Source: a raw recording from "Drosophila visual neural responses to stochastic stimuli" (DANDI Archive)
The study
The authors alter ion channel expression in single neuron types of the fruit fly motion-detection circuit and ask how the timing of excitatory and inhibitory inputs relates to the speed tuning of motion detection. Mi1 is one of the excitatory medulla inputs to the direction-selective T4 cells, which respond to moving light edges.

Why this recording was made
It is one of a collection comparing Mi1 axons in control flies and flies with slowpoke or NaChBac expressed in Mi1. Here a living female overexpresses the potassium channel slowpoke in Mi1. One two-photon panel (930 nm) shows Mi1 axons in the optic lobe with GCaMP6f (brighter when calcium rises). Visual stimuli were used in the session, but what was shown during this clip is not stored; horizontal stripes or uniform flicker are probably stray stimulus light. The clip is raw frames 2535-3314 of 11577, averaged in fours: 195 frames, about 0.31 s apart, 0 to 59.69 s, assuming 13 Hz (the series header says 3 Hz, taken as an error). Averaging hides faster changes. Frames appear already motion-corrected, which can leave black margins and jumps; smoothed 1 px, fixed contrast, enlarged 2x, possibly rotated or mirrored. Scale not recorded.

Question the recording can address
Does GCaMP6f fluorescence in the Mi1 axons change over the clip, and if so where, when, and together or independently across the field?

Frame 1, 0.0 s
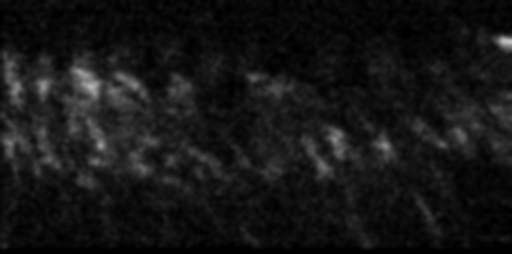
Mi1 neurons repeat once per medulla column, so each axon reports on roughly one point in visual space. From other work, Mi1 belongs to the ON pathway: light reduces glutamate release from L1, relieving inhibition of Mi1, which depolarises, admits calcium and releases acetylcholine onto T4 dendrites in layer M10. T4 compares this excitation with differently timed inputs from neighbouring columns. Slowpoke is a calcium-activated potassium channel, so overexpressing it should add repolarising current and probably reshapes the time course of Mi1 responses. This clip can only show calcium in this one fly; any slowpoke effect needs the controls, and frame averaging blurs fast kinetics.

At the start, the Mi1 processes have weak, uneven GCaMP6f fluorescence. Short, slanted profiles repeat side by side, as expected of columnar axons, and on one side of the field they form two tiers joined by fainter strands, probably arbors in different medulla layers. Thin neurites beyond the brighter profiles are probably connecting axon shafts, though the layers and orientation cannot be assigned with confidence. Some arbors outshine their neighbours, but one frame cannot separate higher calcium from more indicator or better focus. This frame therefore serves as a reference, not proof of rest.

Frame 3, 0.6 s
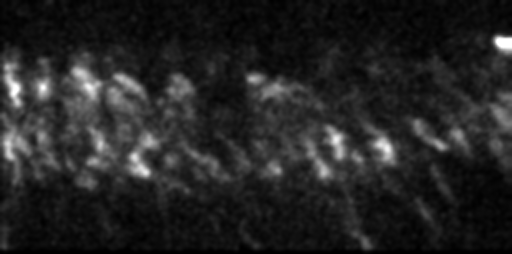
The Mi1 axons probably take up calcium together. Between 0.3 and 0.6 s, GCaMP6f brightens in many columns across the field and in both tiers of arbors, after a mixed first step in which a few arbors brightened slightly while others held or dimmed. The gain is concentrated in the arbors and much smaller in the dark tissue between them, so added stray light alone does not explain it. It is also uneven: some arbors brighten strongly, while neighbours remain dim.

A near-simultaneous rise across columns would fit a shared drive, such as a widespread light increment relieving Mi1 of L1's glutamatergic inhibition, but the stimulus is unknown. If this is calcium, the extra slowpoke current has not abolished calcium entry in these axons. A slight focus shift may contribute, since some thin shafts become clearer while another fades. Whether the arbors later dim together without changing shape will help separate these explanations.

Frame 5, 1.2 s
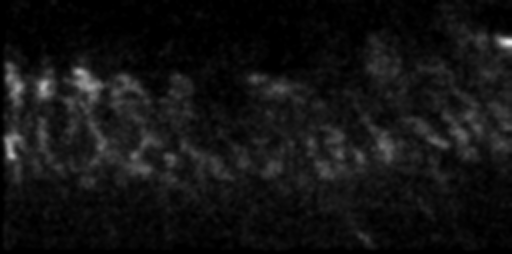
The Mi1 arbors dim across most of the field, probably because a shared, light-driven excitation ends. Arbors in the tier beside the thin shafts fade first, by 0.9 s, while several in the opposite tier hold or brighten slightly; by 1.2 s nearly all are dimmer. Stray light in the cell-free margin drops sharply in the same step. If that light comes from the stimulus, darkening would restore L1-dependent inhibition of Mi1, and extrusion would lower calcium while GCaMP6f releases it. The stray light is much too weak to account for the lost arbor signal directly.

The main upper-tier clump and its neighbours keep their places and outlines, as falling calcium would leave them. Other structures do change: strands linking the two tiers become distinct at 0.9 s, a forked lower-tier arbor breaks into fainter pieces, the thin shafts largely disappear, and a diffuse rounded profile appears beyond the arbors by 1.2 s. Some movement of the living brain through the focal plane therefore probably adds to the dimming. No slowpoke effect on decay can be inferred.

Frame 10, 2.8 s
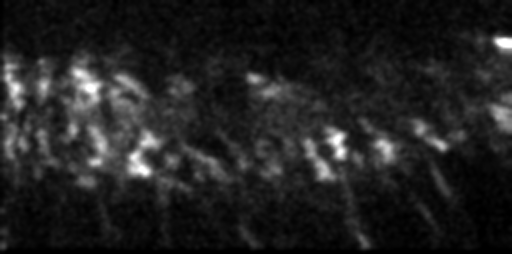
The Mi1 arbors brighten together twice, as expected if repeated light increments excite many columns at once. After staying dim at 1.5 s, both tiers and many columns brighten at 1.8 s, fade together by 2.2 s, recover partly at 2.5 s and rise sharply by 2.8 s. Stray light in the cell-free margin follows the same order, higher at 1.8 s, lowest at 2.2 s and high again by 2.8 s, but changes far less than the arbors. If it reports the stimulus, light relieves Mi1 of inhibition and calcium enters; when it dims, inhibition returns and extrusion takes over within a few hundred milliseconds.

From 1.8 s most arbors keep recognisable outlines as their GCaMP6f signal falls and returns, which favours calcium over movement as the main cause. Focus still interferes: a lower-tier arbor at the field's edge is dim from 1.5 s, thin axon shafts reappear as arbors sharpen, and the diffuse rounded profile fades at 2.8 s. The response is synchronous but unequal between columns, and shows nothing specific to slowpoke.

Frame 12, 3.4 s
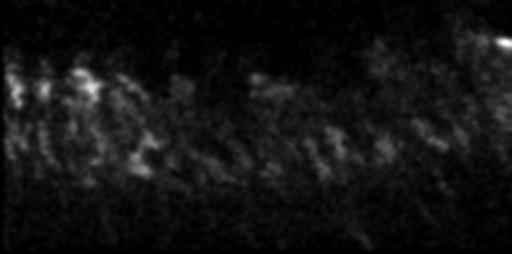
The Mi1 arbors lose GCaMP6f signal together, mostly in one step, probably because their shared drive stops. At 3.1 s the upper tier largely holds and one of its arbors brightens slightly, while several lower-tier arbors begin to fade; by 3.4 s both tiers are dimmer across the field. Stray light in the cell-free margin is at its strongest at 3.1 s and almost gone at 3.4 s. A darkening stimulus would restore inhibition of Mi1, and buffering and extrusion could lower calcium this quickly, with GCaMP6f following over a few hundred milliseconds. Losing the stray light itself explains only a small part of the fall.

The strongest arbors of both tiers, including the forked lower-tier one, keep their outlines as they dim, so movement is not needed as the main cause. It may still contribute: the thin shafts nearly vanish, and the diffuse rounded profile returns faintly. The lower tier loses more, but this is not secure evidence of layer-specific calcium or of faster slowpoke-driven repolarisation.

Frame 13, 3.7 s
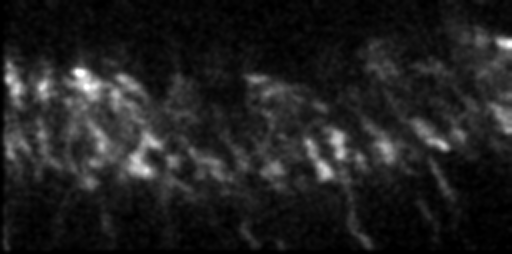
The Mi1 arbors brighten together again within a single 0.3 s step, in both tiers and nearly every column, as renewed common excitation would produce. The forked lower-tier arbor nearly doubles its GCaMP6f signal while keeping its outline. Stray light in the cell-free margin also returns in this step, so a light increment probably relieved Mi1 of inhibition and calcium entered many axons at once.

Some structure changes as well: an upper-tier clump alters shape, a neighbouring arbor emerges beside it, and long axon shafts reappear below the lower tier, so a small focus shift probably contributes. The diffuse rounded profile brightens with the arbors this time, so it is not a consistent opposite of them and cannot by itself diagnose movement.

Brightening has now recurred at about 0.6, 1.8, 2.8 and 3.7 s, roughly once a second. Since the falls at 1.2, 2.2 and 3.4 s each coincided with a drop in stray light, a fluctuating light stimulus explains this timing better than rhythmic brain movement. None of it isolates slowpoke.

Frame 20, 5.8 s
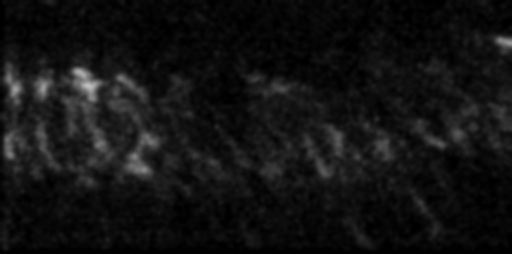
The Mi1 arbors stay active for about 1.5 s, with one brief dip, then lose their GCaMP6f signal together. Both tiers peak near 4.3 s, drop by about a third or more at 4.6 s, recover by 4.9–5.2 s, then fade in two steps to 5.8 s. Many outlines persist as they dim, including the forked lower-tier arbor and the strongest upper-tier clump, so falling calcium is the likelier cause: reduced shared drive, with extrusion outpacing entry. Stray light in the cell-free margin also declines after 5.2 s. The lower-tier arbors farther along the row fade most.

Movement still contributes. At 5.8 s one thin axon shaft stays clear while its neighbour nearly vanishes, and strands linking the tiers stand out as the tissue between them darkens. The diffuse rounded profile is visible at 4.9–5.2 s while the arbors are bright, and does not return as they dim, so its relation to them remains inconsistent. The irregular spacing of these changes fits a fluctuating drive better than a fixed one-second rhythm. Nothing here is specific to slowpoke.

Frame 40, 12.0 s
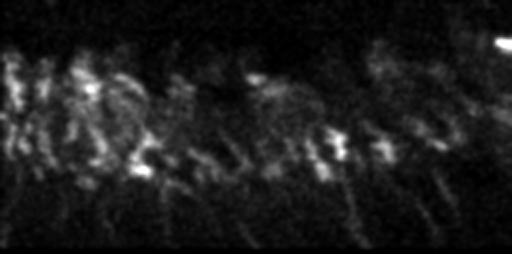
The Mi1 arbors spend nearly five seconds with little calcium, then take it up together as stimulus light probably starts to fluctuate again. They are already near their low at 6.2 s, apart from a small recovery at 6.5–6.8 s, and stay dim until 10.5 s. During this time stray light in the cell-free margin holds an almost constant middle level, unlike its large swings before 5.5 s. Steady light would leave Mi1 with weak drive, so extrusion keeps calcium low.

Between 10.5 and 11.1 s GCaMP6f in the arbors roughly doubles across both tiers as the stray light jumps. The forked lower-tier arbor, the main upper-tier clump and the slanted strand below it gain signal with similar outlines, which fits ON-driven calcium entry. By 12.0 s the fork and several lower-tier arbors brighten further.

Focus adds local differences: at 6.8 s an upper-tier arbor midway along the row nearly vanishes as a thin shaft sharpens, and the edge body brightens by 9.8 s, before the arbors. Neither the low nor the rise isolates slowpoke.

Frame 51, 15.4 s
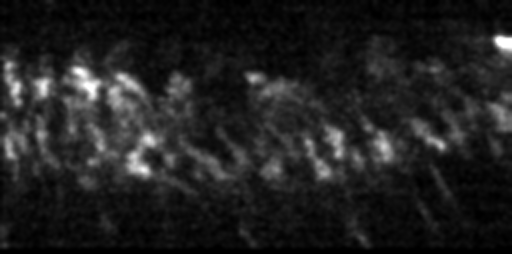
The Mi1 arbors stay active together, with common dips and one local divergence. GCaMP6f eases to a shared dip at 13.5 s with most outlines intact, recovers, then drops steeply at 14.5 s in nearly every column and rebounds in one step by 14.8 s. Stray light in the cell-free margin is fluctuating again and rises strongly at 14.8 s. A common light-driven excitation that briefly fails and returns would explain this, with extrusion lowering calcium in between.

At 14.2 s, just before the deep dip, the columns diverge: the forked lower-tier arbor and the main upper-tier clump brighten while the paired lower-tier arbors farther along the row fade and blur. Columns viewing different points could have received different input, but the faded arbors lose sharpness and a nearby thin shaft fades with them, so a local tilt of the living brain is at least as likely.

By 15.4 s the upper-tier arbors match or exceed their brightness at 12.0 s, whereas the slanted strand below the clump and the paired arbors remain dimmer. This difference is not secure evidence of layer-specific calcium.

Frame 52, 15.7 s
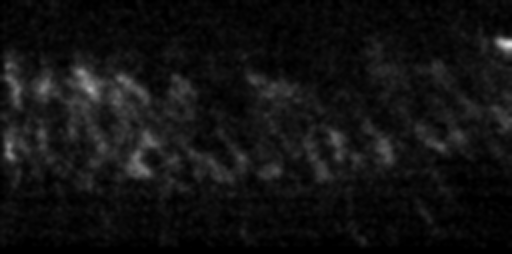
The Mi1 arbors lose GCaMP6f signal together within one 0.3 s step, in both tiers and nearly every column, ending a bright phase that began near 10.8 s. The forked lower-tier arbor, the slanted upper-tier arbors and the paired arbors farther along the row roughly halve in signal while their outlines stay recognisable. Stray light in the cell-free margin also falls. A shared loss of excitatory drive, with extrusion and buffering removing calcium, explains this best, since GCaMP6f can fall substantially in a few hundred milliseconds. The collapse comes about ten seconds after the previous sustained fall near 5.5–5.8 s, as a repeating stimulus might impose.

Some changes could reflect focus: the main upper-tier clump becomes a simpler slanted streak, several thin axon shafts fade, and the edge body shrinks. Weak signal alone can make faint branches and shafts disappear, so these losses are not firm evidence of movement. The diffuse rounded profile fades with the arbors. The fall is synchronous, but it is about as fast as the averaging allows, so its speed cannot be credited to slowpoke.

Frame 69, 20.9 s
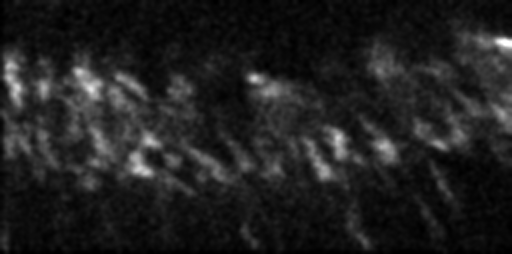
The Mi1 arbors stay low for nearly five seconds, then take up calcium together between 20.0 and 20.9 s. Through the low, stray light in the cell-free margin remains steady; it jumps at 20.9 s as the fork, paired arbors and upper tier make their largest step, many with similar outlines. Sustained rises at 10.8–11.1 and 20.6–20.9 s, and falls at 5.5–5.8 and 15.4–15.7 s, suggest a cycle of about five seconds of fluctuating light and five of steady light. ON-driven calcium entry across many columns is therefore the best reading of the rise, though thin shafts and the diffuse rounded profile sharpen a little too.

One cluster breaks from the group during the low. The columns nearest the intense edge body gain GCaMP6f signal, become the brightest arbors at 18.2–18.5 s, and have largely faded by 20.0 s. They could view a different part of the scene, or respond after the fluctuation stops. However, slanted strands joining the tiers emerge there just as the edge body nearly vanishes, so local tissue movement is at least as likely. Nothing here isolates slowpoke.

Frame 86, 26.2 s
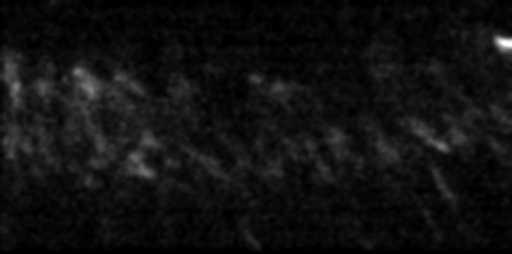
The Mi1 arbors hold another active phase of nearly five seconds, much like the previous one, then lose calcium together. GCaMP6f fluctuates on the way, dipping near 22.2–22.5 s and peaking around 24.0 s, while stray light in the cell-free margin also fluctuates. The fall is fast, mostly between 25.5 and 26.2 s, and the clump and fork remain recognisable while the edge body stays intense, so withdrawal of a common drive fits better than movement. It comes about ten seconds after the previous collapse.

One arbor also flares on its own. The arched upper-tier arbor above the paired arbors rises from 22.5 s, reaches more than twice its earlier signal at 23.1 s, and is nearly back to the level of its neighbourhood by 23.7 s. Its shape persists and fine strands descending from it brighten too, whereas other upper-tier arbors change little. A calcium rise in one Mi1 column is likely, from local ON input or an intrinsic depolarisation.

Late in the phase the paired arbors and columns nearer the edge body fade before the clump, perhaps through different input or a slight tilt. None of this isolates slowpoke.

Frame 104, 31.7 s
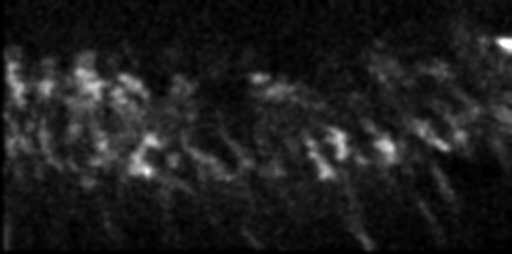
The Mi1 arbors remain in a shared low for about four seconds, then take up calcium again in fluctuating steps. Having collapsed by 26.2 s, GCaMP6f stays low with only a slight further decline to 28.9 s, while stray light in the cell-free margin holds steady. The columns nearest the edge body brighten briefly at 26.5 s, with the arbor at the opposite margin, and hold up again near 28.0 s. This resembles their brightening near 18.5 s in the previous low, and could be a response after the fluctuation stops or a recurring tissue shift.

From 30.2 s the main upper clump and its neighbours brighten, followed by the fork, and most are much brighter by 30.8 s. Fluctuation in the stray light resumes at this time, ten seconds after the last rise, which supports light-driven calcium entry. Both then dip sharply at 31.4 s and rebound at 31.7 s, when the fork, paired arbors and columns near the edge body join in strongly. The staggered recruitment may reflect different visual inputs, although long shafts emerge and the clump changes shape, so some movement contributes. Nothing here isolates slowpoke.

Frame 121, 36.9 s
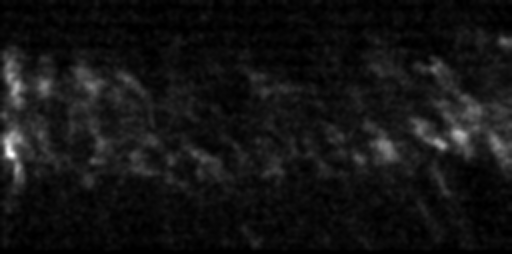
The Mi1 arbors complete another active phase, fluctuating together before their calcium falls. Both tiers peak at 32.6 s, dip at 33.2 s, stay fairly bright until 34.5 s, and dip again at 34.8–35.1 s as the diffuse rounded profile emerges. The upper clump and fork rebound at 35.7 s, but most arbors then fade by 36.3 s. Stray light in the cell-free margin fluctuates throughout the bright phase and settles after about 36 s, so loss of a common light-driven excitation, with extrusion outpacing entry, fits the final fall.

Columns separate as the phase ends. At 35.7–36.0 s those nearest the edge body almost vanish while the main upper clump persists; at 36.6 s they are among the brightest, as the clump, fork and paired arbors sink. The edge body does the opposite, intense at 36.0 s and faint at 36.9 s, and the arbor pattern itself changes, which favours tilting tissue. A similar exchange followed the previous two bright phases, so any movement may be linked to the stimulus ending.

A lower-tier arbor at the opposite margin reappears brightly at 35.7 s and persists. Local input or movement into view could explain it. Neither pattern isolates slowpoke.

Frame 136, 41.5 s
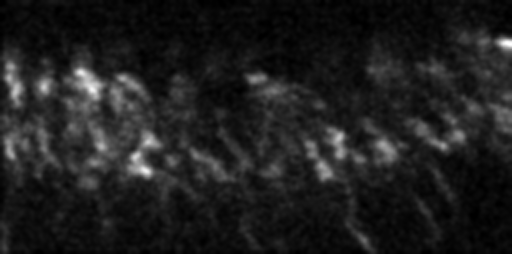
The Mi1 arbors pass through a low of about four seconds and then take up calcium again across both tiers, on the same ten-second schedule as the earlier rises. Most fade by 37.5 s, and the paired lower-tier arbors and the columns nearest the edge body almost vanish by 39.4 s, while the main upper clump stays faintly visible. Stray light in the cell-free margin is steady until it rises at 40.6 s. Between 40.3 and 40.6 s the clump, fork and paired arbors brighten sharply with largely preserved outlines, as renewed ON input would produce.

The response is not sustained at first. At 40.9–41.2 s the arbors fall back almost to their earlier level as the stray light dips, then recover strongly with it at 41.5 s. Calcium that follows light fluctuations this closely needs rapid entry and rapid extrusion.

The edge body is already intense from 39.4 s, while the arbors are dim, so a general gain in detected light is unlikely. Long shafts sharpen by 41.5 s, and the lower-tier arbor at the opposite margin fades and returns only partly, so focus still contributes. Nothing isolates slowpoke.

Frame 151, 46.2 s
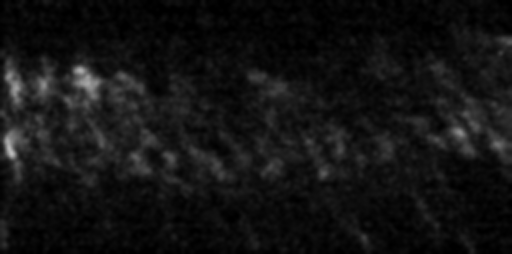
The Mi1 arbors go through another fluctuating active phase that ends about ten seconds after the previous one. Both tiers dim by 42.2–42.5 s, rebound by 42.8–43.4 s, dip again at 44.0 s and peak at 45.2 s, when the main upper clump, fork and paired arbors are all bright. Stray light in the cell-free margin also fluctuates, so most of this is probably Mi1 following changing light, with calcium entry and extrusion alternating. The edge body fades at 42.2–42.5 s too, so movement may add to that dip.

Between 45.2 and 46.2 s the fork, paired arbors and most shafts fade sharply, as withdrawal of common drive would produce. The columns nearest the edge body do not fall as far, and stand out as that body nearly vanishes; the lower-tier arbor at the opposite margin dips and then strengthens as a bright streak. The same pattern followed the earlier bright phases, near 18.5 and 36.9 s. The tissue has probably shifted to a similar position, although a response after the fluctuation stops remains possible in those columns. The speed of the fall says nothing secure about slowpoke.

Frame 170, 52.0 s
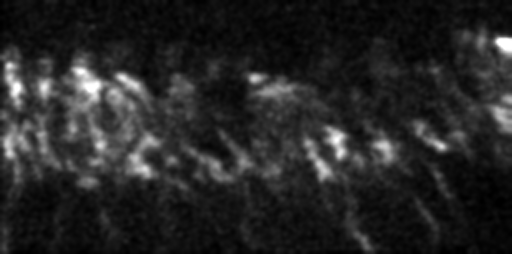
The Mi1 arbors sink into a shared low lasting about four seconds, then take up calcium again in steps from 50.5 to 52.0 s. GCaMP6f decays within a few hundred milliseconds, so so long a low is not slow indicator decay; it needs sustained weak drive. Stray light in the cell-free margin is nearly constant throughout, as in the earlier lows, so Mi1 probably receives steady light that does not excite it strongly. The main upper clump and its slanted neighbour stay faintly recognisable, while the columns nearest the edge body outlast the rest and the edge body itself is faint, so the tissue may also sit slightly displaced there.

At 50.5 s the clump and fork roughly double in signal in one step, ten seconds after the previous rise, and the edge body intensifies in the same step. They slip back at 51.1 s as the rounded profile appears, then brighten strongly by 52.0 s, alongside a rise in stray light. Calcium entry from renewed ON input fits this recovery. Ring-like strands and shafts sharpen as well, so movement still contributes. Nothing isolates slowpoke.

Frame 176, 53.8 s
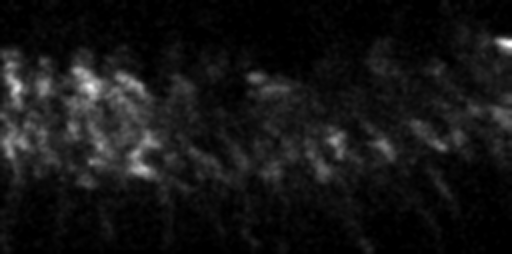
The Mi1 arbors go through a dip and rebound lasting under two seconds, shared by both tiers, as if following a change in light. GCaMP6f falls in nearly every column by 52.3 s, stays lower through 52.9 s, climbs to a second peak at 53.5 s, then drops again in one step. Stray light in the cell-free margin follows the same sequence, low from 52.3 to 52.9 s, high at 53.2–53.5 s and low at 53.8 s, but changes far less. The main upper clump, its slanted neighbour and the fork keep their outlines throughout, so loss and return of a common excitatory drive is the likeliest cause, with calcium entry briefly outpacing extrusion at the peak.

The columns recover unequally. The fork is brighter at 53.5 s than at 52.0 s, while the paired lower-tier arbors regain only part of their signal. Different visual inputs could do this, but the edge body also narrows during the dip and recovers with the arbors, so slight tissue movement may contribute. At 0.3 s per frame, these fast steps say nothing secure about slowpoke.

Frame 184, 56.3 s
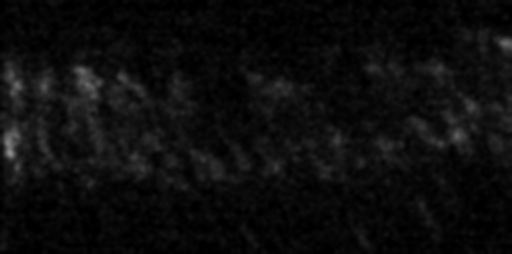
The Mi1 arbors dim, rebound and dim again, and the two lows probably have different causes. At 54.2 s both tiers fade just as stray light in the cell-free margin reaches its lowest point, so a brief darkening that restores inhibition of Mi1 would explain much of the dip. The diffuse rounded profile also becomes prominent and a second diffuse mass appears around the edge body, so the tissue probably moved too. By 54.5 s the main upper clump, fork and paired arbors brighten strongly and the shafts sharpen; the clump stays bright through 55.7 s.

The second fall comes between 55.7 and 56.3 s, about ten seconds after the previous collapse, and the stray light stops fluctuating after it. This fits the end of a period of changing light, with common drive withdrawn and extrusion lowering calcium. Most arbors dim while the edge body is still intense, so falling calcium is plausible. The lower-tier arbor at the opposite margin has already brightened, and by 56.3 s the edge body fades while the columns nearest it remain visible, as after earlier bright phases, again suggesting a small shift. Neither fall can measure slowpoke's effect.

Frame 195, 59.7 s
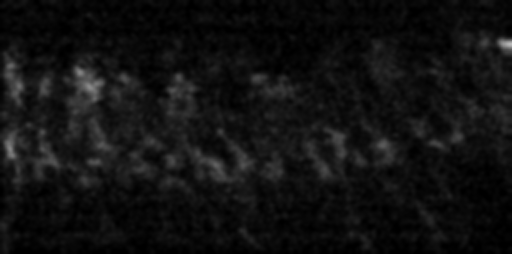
One Mi1 column probably undergoes a large calcium rise of its own, the strongest independent event in the clip. Between 56.9 and 57.2 s GCaMP6f more than triples in the main upper-tier clump and rises about sixfold in one of the paired strands descending from it, and the clump peaks at 57.5 s; adjacent columns show no matching rise. The lit strands match faint ones visible before and after, so an arbor filling with calcium explains this better than movement. Entry through voltage-gated channels in one depolarised Mi1 cell would fit. It begins about a second after the fluctuating light has stopped, while stray light is nearly constant, so a spontaneous depolarisation is likelier than an ON response, although a local stimulus cannot be excluded.

The signal falls markedly by 58.5 s, rebounds slightly in the clump at 58.8 s and is near its earlier level by 59.7 s, as extrusion and indicator unbinding would produce. The clipped peak prevents a full decay measurement, so slowpoke's effect remains untested.

Elsewhere, the other arbors stay in their low phase. Columns nearest the edge body brighten at 56.9 s, then fade as that body intensifies by 59.1 s, again favouring a small tissue shift.

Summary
Mi1 neurons repeat once per medulla column. From other work, light relieves glutamatergic, and partly GABAergic, inhibition in the ON pathway (PMC6845231), so Mi1 depolarises, takes up calcium and excites T4. Overexpressed slowpoke should add calcium-activated repolarising current.

Here the Mi1 arbors, in two probable layers, cycled between about five seconds of raised, fluctuating GCaMP6f signal and five seconds of low signal. Sustained rises began near 10.8, 20.6, 30.5, 40.5 and 50.5 s; sustained falls came near 5.5, 15.5, 25.7, 36, 45.7 and 56 s. Stray light in the cell-free margin fluctuated strongly in bright phases and was nearly steady in lows. Within bright phases many brief dips, such as those at 2.2, 3.4, 31.4, 41.2 and 54.2 s, coincided with darker moments. Arbor outlines mostly persisted, so light-driven calcium entry and later extrusion explain most of the shared change. Brain movement added to it, most clearly near 18.5, 36.9 and 46.2 s. Two arbors also flared on their own, at 23.1 and 57.2–57.5 s.

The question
The movie largely answers it. Fluorescence changes in both tiers and nearly all columns, mostly together, on a ten-second cycle (if 13 Hz is the true rate). The main clump and fork are two to three times brighter in bright phases than in lows; columns near the edge body change least. A control fly and two of three other slowpoke flies show a similar ten-second cycle, the third only weakly, which supports a repeated stimulus rather than an effect of slowpoke or chance movement. The stimulus itself is not recorded, so its pattern is inferred. Independent changes are few: the single-column surge at 57.2–57.5 s is the clearest, the arched arbor's flare at 23.1 s the next. Columns near the edge body also diverge early in the lows, where movement is hard to exclude. No slowpoke effect on size or speed can be identified from this clip.

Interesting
1. One column flared alone near 57 s, filling the upper clump and its descending strands, about a second after the fluctuating light stopped. A spontaneous depolarisation in one Mi1 cell seems likelier than a local ON response. I am fairly confident it is calcium, but less so of its cause. The smaller flare at 23.1 s came during fluctuating light and could be either. Repeated recordings in darkness, with local flashes and a calcium-insensitive red reference, would test this.

2. Mi1 calcium stayed low for about five seconds under apparently steady light, yet rose within about half a second when the light began to fluctuate. This fits a neuron that reports changes in light more than its mean level; confidence is moderate, because neither screen brightness nor pattern is known. Aligning the stimulus record with unaveraged frames would test it and allow comparison with controls.

3. Columns nearest the edge body often stood out one to three seconds after a bright phase ended, as the edge body dimmed, for example near 18.5, 26.5, 36.6, 46.5 and 56.9 s. They may view a different part of the scene, or the brain may shift when the stimulus stops. I favour movement, with moderate confidence. Volumetric imaging with a red reference, and receptive-field mapping, would decide.

